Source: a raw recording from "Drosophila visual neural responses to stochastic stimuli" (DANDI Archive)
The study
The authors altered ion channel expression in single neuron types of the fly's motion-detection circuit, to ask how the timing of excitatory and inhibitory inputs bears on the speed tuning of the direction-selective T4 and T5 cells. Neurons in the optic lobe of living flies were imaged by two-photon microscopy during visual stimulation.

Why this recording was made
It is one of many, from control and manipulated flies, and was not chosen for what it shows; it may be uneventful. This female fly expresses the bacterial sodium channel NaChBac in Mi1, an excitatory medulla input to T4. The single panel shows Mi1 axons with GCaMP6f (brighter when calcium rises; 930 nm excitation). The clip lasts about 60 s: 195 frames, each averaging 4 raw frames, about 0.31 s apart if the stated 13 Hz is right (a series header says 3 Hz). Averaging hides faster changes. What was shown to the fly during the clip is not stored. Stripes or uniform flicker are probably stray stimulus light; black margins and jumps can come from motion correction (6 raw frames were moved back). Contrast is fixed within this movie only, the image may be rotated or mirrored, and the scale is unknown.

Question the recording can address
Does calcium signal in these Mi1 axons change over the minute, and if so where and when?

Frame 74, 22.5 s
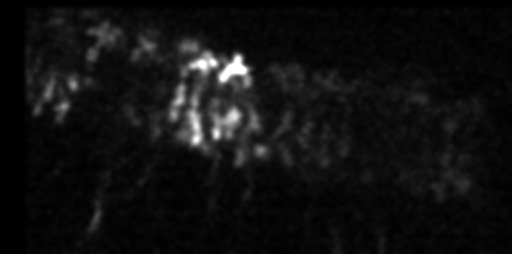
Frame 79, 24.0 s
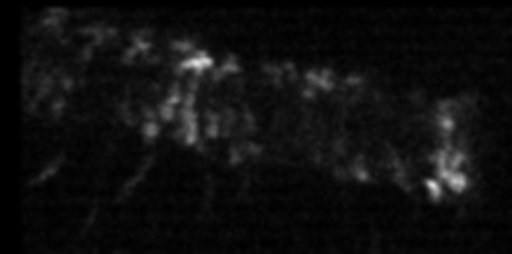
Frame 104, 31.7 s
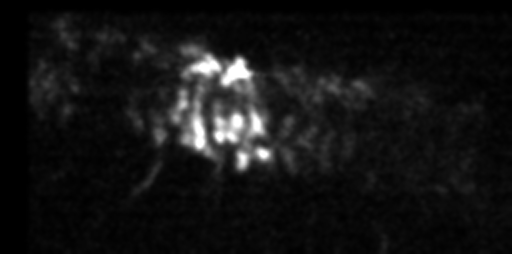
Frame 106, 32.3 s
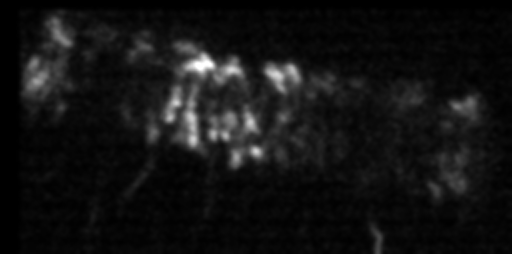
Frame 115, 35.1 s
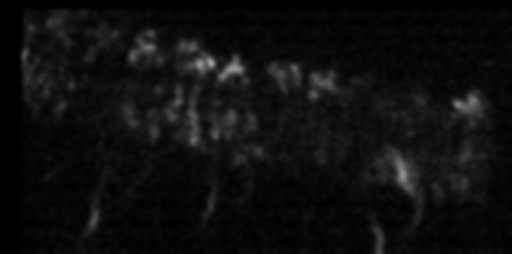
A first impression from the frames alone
One Mi1 axon fires abrupt, repeated, similarly large events with its own timing. Seen: the arbor and the same mid-level swelling flare together at 22.5, 36.9–37.2, 44.0, 52.3 and 54.2–54.5 s, often going from dim to near maximum in one frame. At 37.2 and 54.5 s nearby arbors and lower swellings change little. Several peaks look similarly high (22.5, 31.7, 44.0, 54.5 s), although display saturation limits this comparison. Known: Mi1 normally gives graded responses to light, while NaChBac gives regenerative sodium current. Inference: near all-or-none bursts in one axon would point to a NaChBac-made spike or plateau, whereas graded peaks would point to visual drive.

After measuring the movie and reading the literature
One fly axon flashes abruptly, partly independently
In one fly whose Mi1 visual neurons carry an added bacterial sodium channel, one axon brightened 18 times in a minute, often abruptly and partly independently of its neighbours, but the flashes varied threefold in size and nothing in the recording shows whether the added channel or the visual display caused them.

Mi1 cells carry signals about brightening, column by column, to motion-sensing T4 cells. Here they express NaChBac, a slow sodium channel. The tests that would assign a cause (darkness, the stimulus log, raw 13 Hz traces, epoch-matched controls) could not be run, so the cause is untested.

What is seen is one column in one fly. Its arbor and mid-level swelling vary together (r=0.87) and flare 18 times in 60 s; in 10 of 17 scored events one 0.31 s frame carries at least 84% of the rise. At 36.9 and 54.5 s four nearby sites stay flat; at 31.7 s all four rise. Timing is thus only partly its own. Clipping flatters the likeness of peaks: in unclipped pixels 18 peaks span threefold, and the 16 larger ones have a CV of 0.17.

Does NaChBac cause the abruptness? Large one-frame rises occur at 25/30, 25/30 and 27/30 sites in three NaChBac flies, 4/30 in one Slo fly and 1/30 in the usable control. But that control reaches 21/30 in its later, weak part, the dim control 8/15, and per-event abruptness overlaps between genotypes. Rises fall into two classes in this arbor, yet also at 97% of control sites. Independence between columns is clear in two of three NaChBac flies; the third resembles controls.

Does vision drive it? A 10 s component leads at 18/30, 29/30 and 25/30 NaChBac sites, 30/30 Slo and 13/15 dim-control sites, but 8/30 in the usable control. Reading it as a stimulus cycle is inference. It explains only 0.106 of this arbor's variance, and the event times do not cluster significantly on it (p 0.29).

Could processing have produced this? Averaging four raw frames hides fast changes, can make a sub-second graded rise look like one step, and can scatter or even out peak heights. Smoothing and thin optical sections can mix neighbouring columns: the swelling also correlates with its right neighbour (0.56). The excerpts come from different parts of each session, so genotype and stimulus are confounded. None of these would light one column alone.

I favour visual drive, perhaps steepened by NaChBac (about 50%), over graded drive alone (33%) or autonomous spikes (14%). Prolonged NaChBac depolarizations are already known in fly Kenyon cells (PMC12487611); what is left as new is a description of abrupt calcium events in a NaChBac Mi1 column. The source paper itself could not be opened.

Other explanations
1. Graded Mi1 responses to a changing, spatially structured stimulus, looking abrupt through GCaMP6f nonlinearity and 0.31 s averaging, about 33%. For: threefold spread of 18 peaks, 10 s component, shared events. Against: large rises at most sites in 3/3 NaChBac flies and few in 1/1 Slo fly, at unmatched epochs.
2. Autonomous all-or-none NaChBac spikes or plateaus, about 14%. For: two rise classes here, solitary flashes at 36.9 and 54.5 s, no significant phase clustering. Against: threefold peak spread; 10 s component; and two rise classes are not specific: at 90%, 60% and 23% of sites in NaChBac flies, 43% in Slo and 97% in the control.
3. Artefact, about 3%. Motion and stray light would not light one column while neighbours stay flat; unclipped pixels show the events. Clipping does exaggerate the equality of peaks.

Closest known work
Nearest: PMC12487611 (opened; passages read). NaChBac in Drosophila Kenyon cells gave prolonged transient depolarizations in 5/7 cells and 0/7 controls; it cites similar events in other neurons. Same: channel, animal, slow regenerative-looking events. Differs: patch recording of spiking olfactory neurons, reduced odour-evoked calcium. Left as new: only the description of abrupt calcium events in a NaChBac Mi1 column; the mechanism is untested here.
PMC8891015 (opened; passages read): voltage of Mi1 and other T4 inputs under white noise and moving edges. Same: Mi1 with visual drive. Differs: voltage; no NaChBac match in the passages read.
PMC3235547 (not opened; summary): spikes with graded signals in fish bipolar cells, a native case.
PMC13211874 (opened): no match for NaChBac.

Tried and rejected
Withdrawn from my first draft: flashes leaning to one phase of 10 s (Rayleigh p 0.29, R 0.26); 'exactly 10 s' (main population mean fits 62 raw frames; usable control 94); less neighbour correlation in all NaChBac flies (2 of 3).
Bimodal rises as a NaChBac signature: fails, 97% of control sites show it. Even peaks: NaChBac site CVs 0.31, 0.24, 0.23 against Slo 0.30 and controls 0.38, 0.36, with overlap.
Shared raw-frame clock: Slo against another NaChBac fly gave r about 0.47 near the expected lag but equally strong negative values at other lags; phases differ between flies.
Background as stray-light monitor: follows the signal in main (r 0.47), so uninformative.
First registration of the usable control failed (30 px jumps), redone. Dim-control sites were hand-picked (15) after registration failures.

